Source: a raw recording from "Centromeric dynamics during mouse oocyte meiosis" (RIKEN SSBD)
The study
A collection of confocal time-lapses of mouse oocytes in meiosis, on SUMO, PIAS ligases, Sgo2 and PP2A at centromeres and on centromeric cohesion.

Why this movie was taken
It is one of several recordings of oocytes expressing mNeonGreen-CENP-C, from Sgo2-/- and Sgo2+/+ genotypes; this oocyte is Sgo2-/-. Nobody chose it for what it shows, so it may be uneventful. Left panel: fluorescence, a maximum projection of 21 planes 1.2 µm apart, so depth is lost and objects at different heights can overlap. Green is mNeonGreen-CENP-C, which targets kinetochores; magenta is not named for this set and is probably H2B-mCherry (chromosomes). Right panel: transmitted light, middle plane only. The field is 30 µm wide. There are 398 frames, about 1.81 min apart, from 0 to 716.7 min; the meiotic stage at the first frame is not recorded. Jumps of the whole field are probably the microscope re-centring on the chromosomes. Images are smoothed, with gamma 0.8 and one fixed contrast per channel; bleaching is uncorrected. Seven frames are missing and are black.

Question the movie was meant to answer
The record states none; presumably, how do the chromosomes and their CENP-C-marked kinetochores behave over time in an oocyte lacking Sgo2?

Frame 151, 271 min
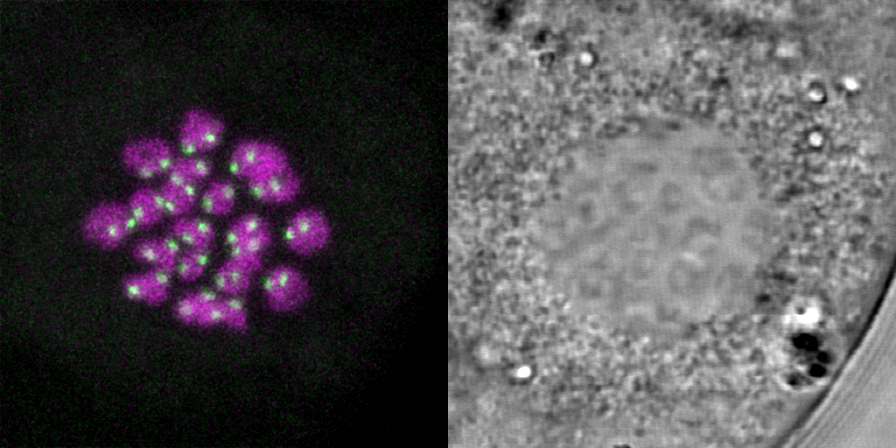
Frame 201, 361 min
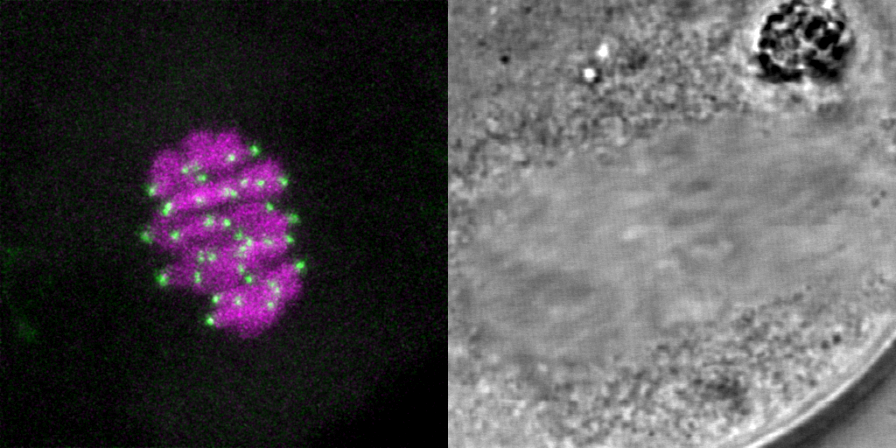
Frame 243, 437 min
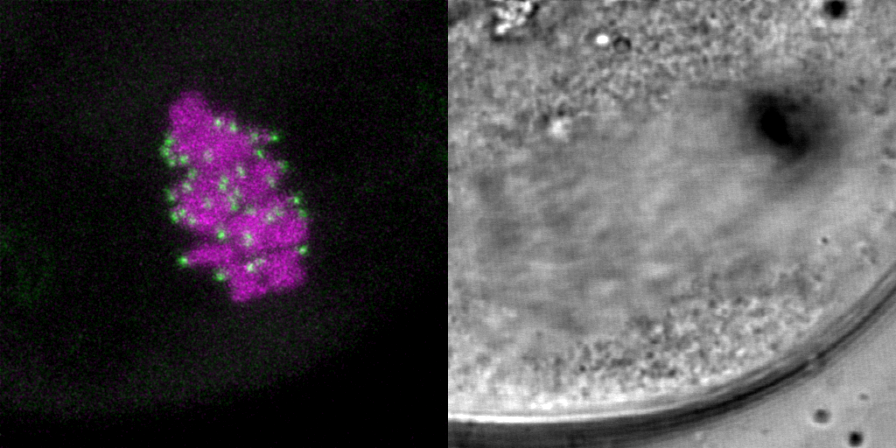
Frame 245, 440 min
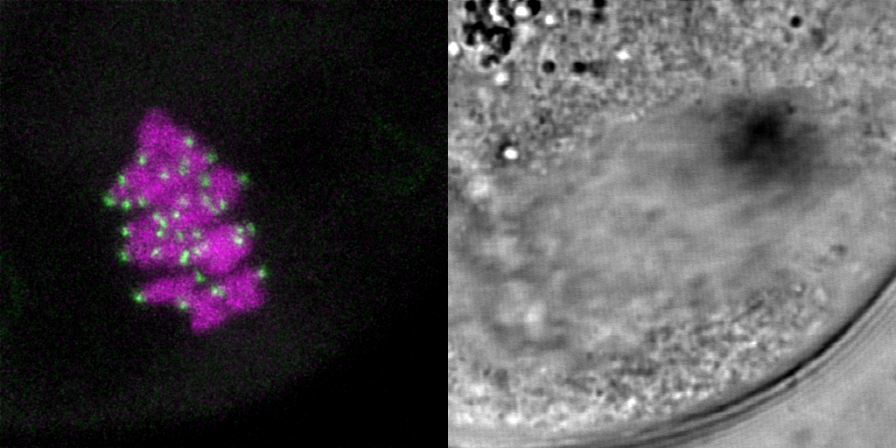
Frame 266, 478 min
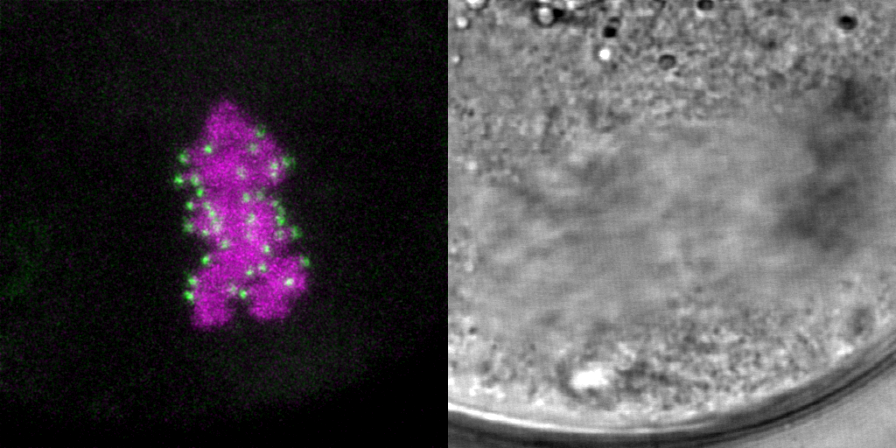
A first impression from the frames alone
Faint signal in the CENP-C channel forms ring- or arc-like structures where the spindle poles should be. Seen in frames: a weak, diffuse CENP-C-channel signal lies well away from any chromatin. It looks like a small open ring or loop near 184-204 min and an arc near 347-361 min. It recurs faintly on one or both sides until the end, for example at 408, 440, 664 and 709 min. When both sides show, they lie roughly on the axis along which the bivalents are stretched, by eye about 26-28 µm apart. Established knowledge: acentriolar MTOCs gather in ring-like arrays at the broad poles of mouse meiotic spindles, and CENP-C is not a standard pole protein. Inference: the spots probably mark the poles, through overexpressed mNeonGreen-CENP-C, autofluorescence or bleed-through. If so, the movie carries an unplanned pole marker. It would separate spindle tilt from lost tension and test whether late plate widening comes with spindle lengthening. By eye, pole spacing looks similar at about 347-408 and 664-709 min, which argues weakly against lengthening. The notes do not mention this signal.

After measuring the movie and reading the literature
Kinetochore tag also marks spindle poles before anaphase
In all six mouse egg cells examined, a fluorescent version of the kinetochore protein CENP-C also faintly lit up ring- and ribbon-shaped structures where the two ends of the division spindle should be, and in the two normal cells where it could be followed this signal vanished within about ten minutes as the chromosomes separated.

What cannot be tested comes first: there is no unlabelled or mNeonGreen-only oocyte, no pole marker, no depth information and no readable source paper. What the green light is bound to is therefore inferred.

What is seen is clear. In this Sgo2-/- oocyte, faint loops and arcs in the CENP-C channel flank the chromosomes from about frame 90. An arc lies within 30° of the plate normal in 236 of 246 edge-on frames. Close to that axis 1.58% of the area is positive, against 0.05% or less beyond 40°, and magenta shows no such preference. The arcs appear when the plate is edge-on and nearly vanish when it faces the viewer: 20/20, then 4/40, then 19/19 frames. Spindle poles should behave so.

All five other movies show them, two Sgo2+/+ and three Sgo2-/-, so Sgo2 loss is not the cause. Shapes fit the acentriolar organising centres that merge into poles in mouse oocytes (PMC4501430).

The other movies add a point this non-dividing oocyte cannot give. In both Sgo2+/+ oocytes that divide, the signal goes as chromosomes part. In L3, arc area falls from 8.35 to 3.71, 0.35 and 0 µm² over frames 132-135. Tracked pole zones stay at least 96% visible to frame 134 while their bright green falls from 27 and 30 to 18 and 14; in L6 it falls from 29 and 44 to 11 and 13 by frame 177. Kinetochores do not dim. A tilt may occur at the same time, so hiding is not fully excluded. The dividing Sgo2-/- oocyte is ambiguous, its poles being at the field edge.

Some measurements go against a simple story. L4 lacks arcs in 115 of 305 elongated frames without dividing, and L8 has many off-axis hits. The signal is thus not a dependable marker in every movie. Absence in meiosis II rests on one oocyte.

Almost no magenta at the arcs rules out bleed-through. Rapid loss argues against stable autofluorescence without excluding it. The best account is weak binding of expressed CENP-C fusion to meiosis-I poles; overexpression may well be the reason. The reader's pole reading holds, but the proposed length test fails because the 30 µm field cuts the late poles.

The nearest precedent opened is PMC13336412, which cites a disputed placing of MIS12, a CENP-C partner, at oocyte poles. Papers using CENP-C fusions describe kinetochores only in the passages returned. CENP-C at these poles was not found in print within ten searches.

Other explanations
1. Autofluorescent organelles gathered at the poles: about 12%. For: weak, in every oocyte, no unlabelled control. Against: lost within 2-4 frames at anaphase in L3 and L6; organelles could disperse then, but hardly this fast.
2. Free mNeonGreen or misfolded fusion at the poles: about 12%. For: only an mNeonGreen-only oocyte separates it. Against: a passive aggregate need not vanish at anaphase.
3. H2B-mCherry bleed-through: <2%.
4. Stray chromosomes: <2%; no magenta, wrong shapes.
5. Cortex, vesicles or field artefact: <3%; the signal follows plate orientation, not the field or oil-like bodies.
6. Apparent loss caused by poles leaving the field, tilting or being covered by chromosomes: about 15% for the two Sgo2+/+ oocytes, about 50% for L1. For: plate elongation drops to 1.07-1.08 just as arcs fade (L3 frame 133, L6 frame 176), so the spindle may tilt. Against: 71-100% of each expected pole zone stayed visible in L3 and L6 as signal fell.

Projection, averaging, excerpting: a maximum projection cannot create bilateral rings without magenta, and they show in single unaveraged frames. It can merge depths, shorten tilted spindles and hide poles behind chromosomes; ring shape and spacing are therefore projected values. The signal is not made by the averaging, which I used only in display panels.

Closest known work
Nearest precedent, PMC13336412 (opened in passages): says an earlier study (not opened) placed MIS12 at spindle poles rather than kinetochores in mouse oocytes; its own immunostaining could not confirm poles, and tagged MIS12 is at kinetochores. MIS12 binds CENP-C (PMC5101189, abstract only). Different protein; no loss at anaphase in the passages returned.

Nearest reporter, PMC13679647 (opened in passages): mNeonGreen-CENP-C mRNA in mouse oocytes with an mNeonGreen-only control; kinetochore localisation, no pole localisation in the passages returned. Its Videos 7 and 8 would be a direct check; not seen.

PMC4507009 (opened in passages): 2mEGFP-CENP-C with H2B-mCherry; kinetochore signals shown peak-enhanced and background-subtracted, which could hide faint poles.

PMC8586017 (opened in passages): CENP-V-GFP at MTOCs, spindle and poles, persisting to MII; unrelated protein.

PMC4501430 (opened in passages): Cep192-labelled MTOCs merge into two poles; the likely host structure, no CENP-C.

PMC7253481 (opened in passages): tdTomato-CENP-C as kinetochore marker; no pole signal in passages returned.

Left as new: a CENP-C fusion signal at meiosis-I poles in 6 of 6 oocytes, and its loss at anaphase I in 2.

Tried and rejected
Using the signal as a spindle ruler in this movie: late poles are 0.2-0.8 µm from the field edge, so spacing saturates.

Chromosome-texture axis: only 14 usable detections.

Claiming loss at anaphase in all three dividing oocytes (my first draft): narrowed to the two Sgo2+/+ after tracking pole zones.

L4 loss after about frame 220 as purely a viewing effect: not proven, because 115 of 305 elongated frames lack arcs.

Absence in MII: checked in one oocyte only (Sgo2+/+ L3). No arc in 11 sampled frames from 212 to 242, 10 of them elongated; the polar zone was fully in field in the median case but as little as 33% in the worst. One cell, so no general claim.

